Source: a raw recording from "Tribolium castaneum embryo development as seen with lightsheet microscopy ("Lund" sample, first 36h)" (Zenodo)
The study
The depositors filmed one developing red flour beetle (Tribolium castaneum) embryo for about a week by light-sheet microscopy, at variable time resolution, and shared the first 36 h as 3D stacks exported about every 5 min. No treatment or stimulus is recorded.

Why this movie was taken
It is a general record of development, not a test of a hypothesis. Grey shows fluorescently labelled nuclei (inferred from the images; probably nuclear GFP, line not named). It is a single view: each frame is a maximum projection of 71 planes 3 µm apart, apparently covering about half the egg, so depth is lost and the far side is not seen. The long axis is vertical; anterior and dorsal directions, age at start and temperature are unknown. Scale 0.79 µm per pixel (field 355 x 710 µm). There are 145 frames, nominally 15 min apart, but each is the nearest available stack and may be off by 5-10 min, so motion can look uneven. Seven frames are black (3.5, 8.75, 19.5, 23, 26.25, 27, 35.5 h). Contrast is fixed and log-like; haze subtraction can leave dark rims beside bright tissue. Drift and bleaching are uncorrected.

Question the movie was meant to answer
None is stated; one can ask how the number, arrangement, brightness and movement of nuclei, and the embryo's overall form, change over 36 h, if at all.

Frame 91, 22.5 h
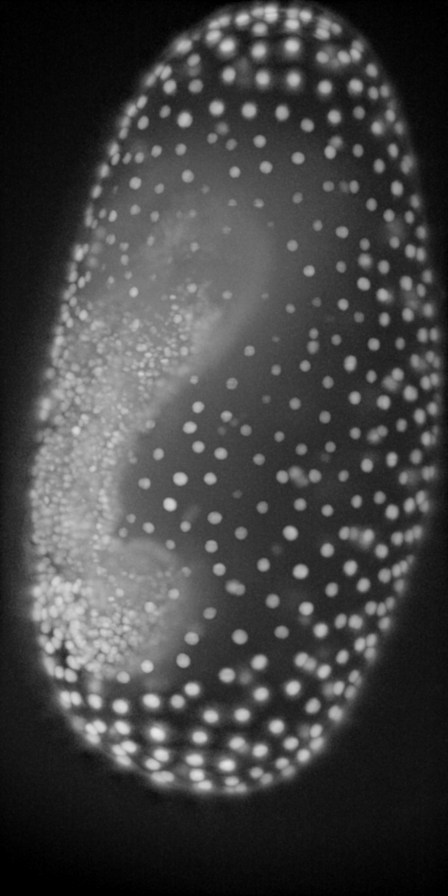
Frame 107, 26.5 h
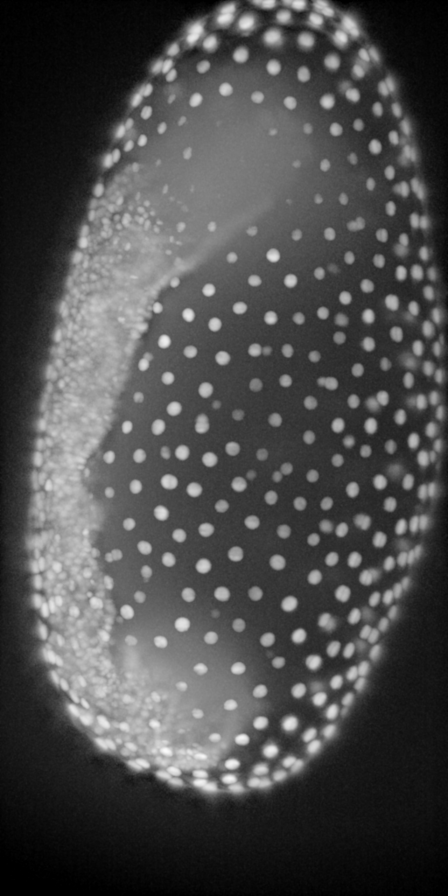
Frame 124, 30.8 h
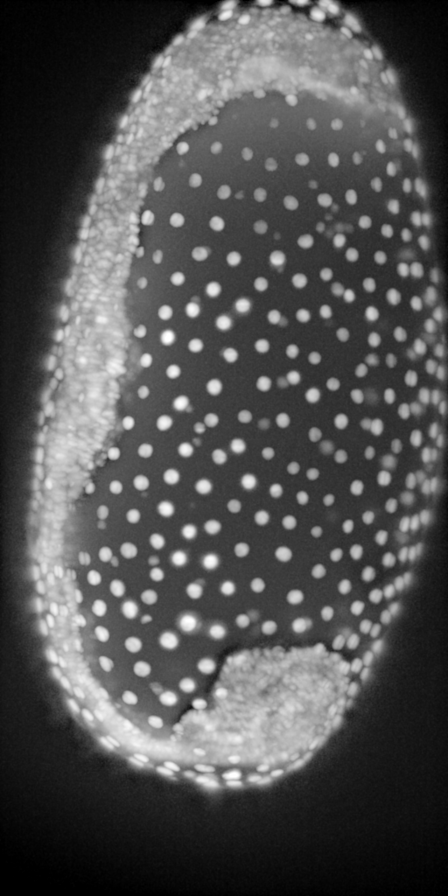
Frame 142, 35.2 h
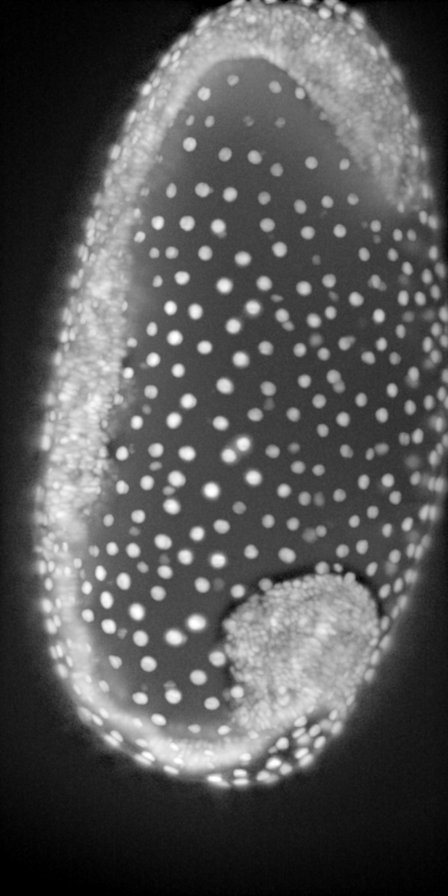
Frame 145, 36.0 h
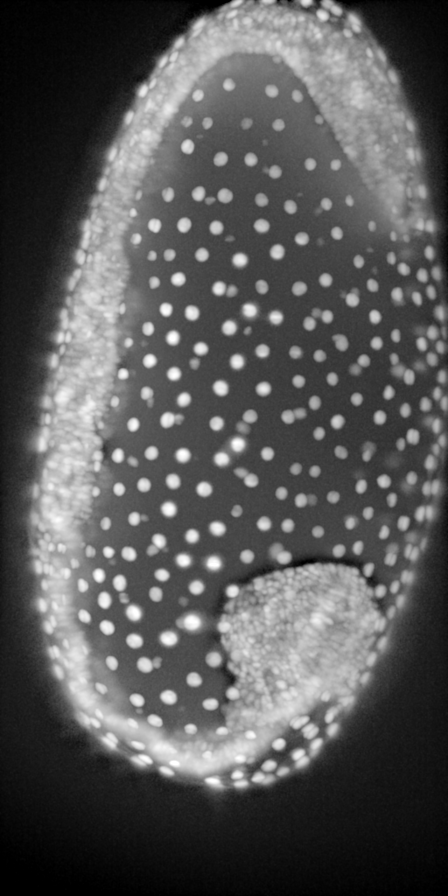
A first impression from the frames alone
Repeated surge and recoil of the germband under an almost stationary serosa. Seen (frame-by-frame notes): from about 29 h the posterior arc, and from about 30 h the head lobe, move by roughly 10-40 µm and partly return about every 0.75 h, while serosal nuclei hardly shift. Net elongation is superimposed. The still serosa argues against stage drift. Inference: a rhythmic contractile source in yolk, amnion or embryo acts well before the late membrane contractions known in beetles. The 15-min sampling with 5-10 min jitter can alias a faster rhythm.

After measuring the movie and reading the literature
Beetle embryo's tail pulses beneath still outer membrane
In one beetle embryo the growing tail slid forward and partly slipped back seven times in about five hours, roughly every 50 minutes if the coarse sampling is not misleading, while the outer membrane barely moved; pulsing of the beetle embryo and yolk had already been mentioned in print.

Three tests the claim needs could not be run: a second embryo, the 5 min stacks with true timestamps, and markers of force or yolk. What follows concerns one embryo.

Late in germband extension the beetle embryo bends round the yolk, its tail over the posterior pole and its head under the anterior pole. Between frames 123 and 145 the tail surges forward 7 times, into frames 124, 127, 130-131, 134, 137, 140 and 144, the last across a black frame, and slips back in between. Nuclear texture, matched forward and back, confirms 6 of 7 surges and 5 of 7 recoils; 123->124 is seen only at the edge. Surge steps average 23 µm and recoil steps 6-22 µm; about 70% of the advance is reversed. Serosal position varies by about 1 µm, without rhythm or correlation with the tail, so the stage did not cause it.

From frame 120 the tail fits a period near 3.3 frames, about 50 min, under every detrend tried. From frame 113 it is weaker, and with linear detrending not significant. The head's inner edge has a similar period and moves with the tail at all six fully sampled surges, but the coupling is modest (step correlation 0.42) and half-windows are mixed. The head's right edge and the trunk's inner edge show no clear rhythm, so "the germband pulses" is best narrowed to its tail and, less firmly, the head margin.

Could the excerpt or projection have produced it? The projection discards depth, and rolling within the serosa is documented, but surge vectors run mainly lengthwise, so roll alone is unlikely. The 15 min excerpt cannot create the back-and-forth motion; it can create the apparent period. Simulating missing stacks, a 22 min rhythm rarely looks this coherent, but a 49 min one manages it in only 10-18% of runs. A faster true rhythm is disfavoured, not excluded. Lack of rhythm before frame 113 may reflect deeper, blurred tissue.

Seen: reversible tail movement inside a still serosa. Untested: cause, force generator and function. The reader's "rhythmic contractile source" is therefore unproven. Nor is early pulsation new: Benton (2018) says germband and yolk "exhibit pulsatile movements" and rotate within the serosa, between serosal closure and thoracic segmentation, citing a 2013 paper that I could not open. Late membrane contraction waves are a different phenomenon. The dataset record mentions no pulsation. What may remain new is a measured period and reversal at a later stage in one embryo, so I score it as a real but known kind of movement.

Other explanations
1. Stage drift or whole-egg motion: rejected; serosal SD about 1 µm, uncorrelated with the tail; about 2%.
2. Roll about the egg's long axis changing which half is projected: documented for early germband extension (PMC4786423). Pure roll should move tissue sideways; surge vectors are mainly lengthwise, about 2 to 1 or more, so it cannot be the sole cause; a roll component remains possible, about 30%.
3. Alias of a faster rhythm (about 11 or 22 min): disfavoured, about 25%.
4. Irregular jumps: the tail rhythm survives AR(1) surrogates from frame 120 (0 of 200) but is not significant from frame 113 with linear detrending; about 7%.
5. Swapped or mis-timed frames: could distort intervals; cannot make the tail move within a still serosa unless stage order is scrambled. About 3% as sole cause; timestamps unavailable.
6. Temperature, stage-control or illumination cycling driving contraction: untestable here; about 5%.

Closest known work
Nearest opened: PMC6047830 (Benton 2018; passages read). It states that, as previously described, the Tribolium germband and yolk exhibit pulsatile movements and rotate within the serosa, between serosal window closure and thoracic segment formation (S1 Movie, not viewable). Same: species, tissue, motion within the serosa. Differs: earlier stage; no period, amplitude or surge-recoil measurement in the passages read. Left as possibly new: numbers for a later stage in one embryo.
PMC3930475 (Benton, Akam, Pavlopoulos 2013): cited there as the original description; tried, not in the open collection. It may contain the period.
PMC4786423 (passages read): 59% of embryos rotate relative to the serosa in early germband extension; serosal cells are fixed under the vitelline membrane, the embryo is not so tethered. Explains the still serosa; not pulsation.
PMC12538966 (passages read): repeated contraction waves of the extraembryonic membranes before serosal rupture; different tissue and much later.
PMC4199486 (passages read): Tc-eve oscillates with about 3 h period at 23-24 °C; no link to this motion.
PMC13569860 and PMC12705995 (keyword search, no match; a text search that returned nothing even for yolk, so weak evidence of absence), PMC8642913 (no relevant match), PMC7645651 (serosal epiboly).

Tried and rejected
Stage drift: rejected. Rhythm before frame 113: not detected, but tissue was blurred and deeper, so absence is not shown. Rhythm in the trunk edge and head right edge: not found. Pure roll: disfavoured by mainly lengthwise vectors. First block matching hit its search limit at one surge and gave wrong matches; repeated with larger blocks and forward-backward consistency. Head-edge finding before frame 116 unreliable. Link with the segmentation clock: no claim, temperature unknown. Corrected from my first version: about 70% of advance is reversed, not four fifths; the 66 µm net includes the step across the black frame; 'abrupt onset near 28 h' withdrawn.

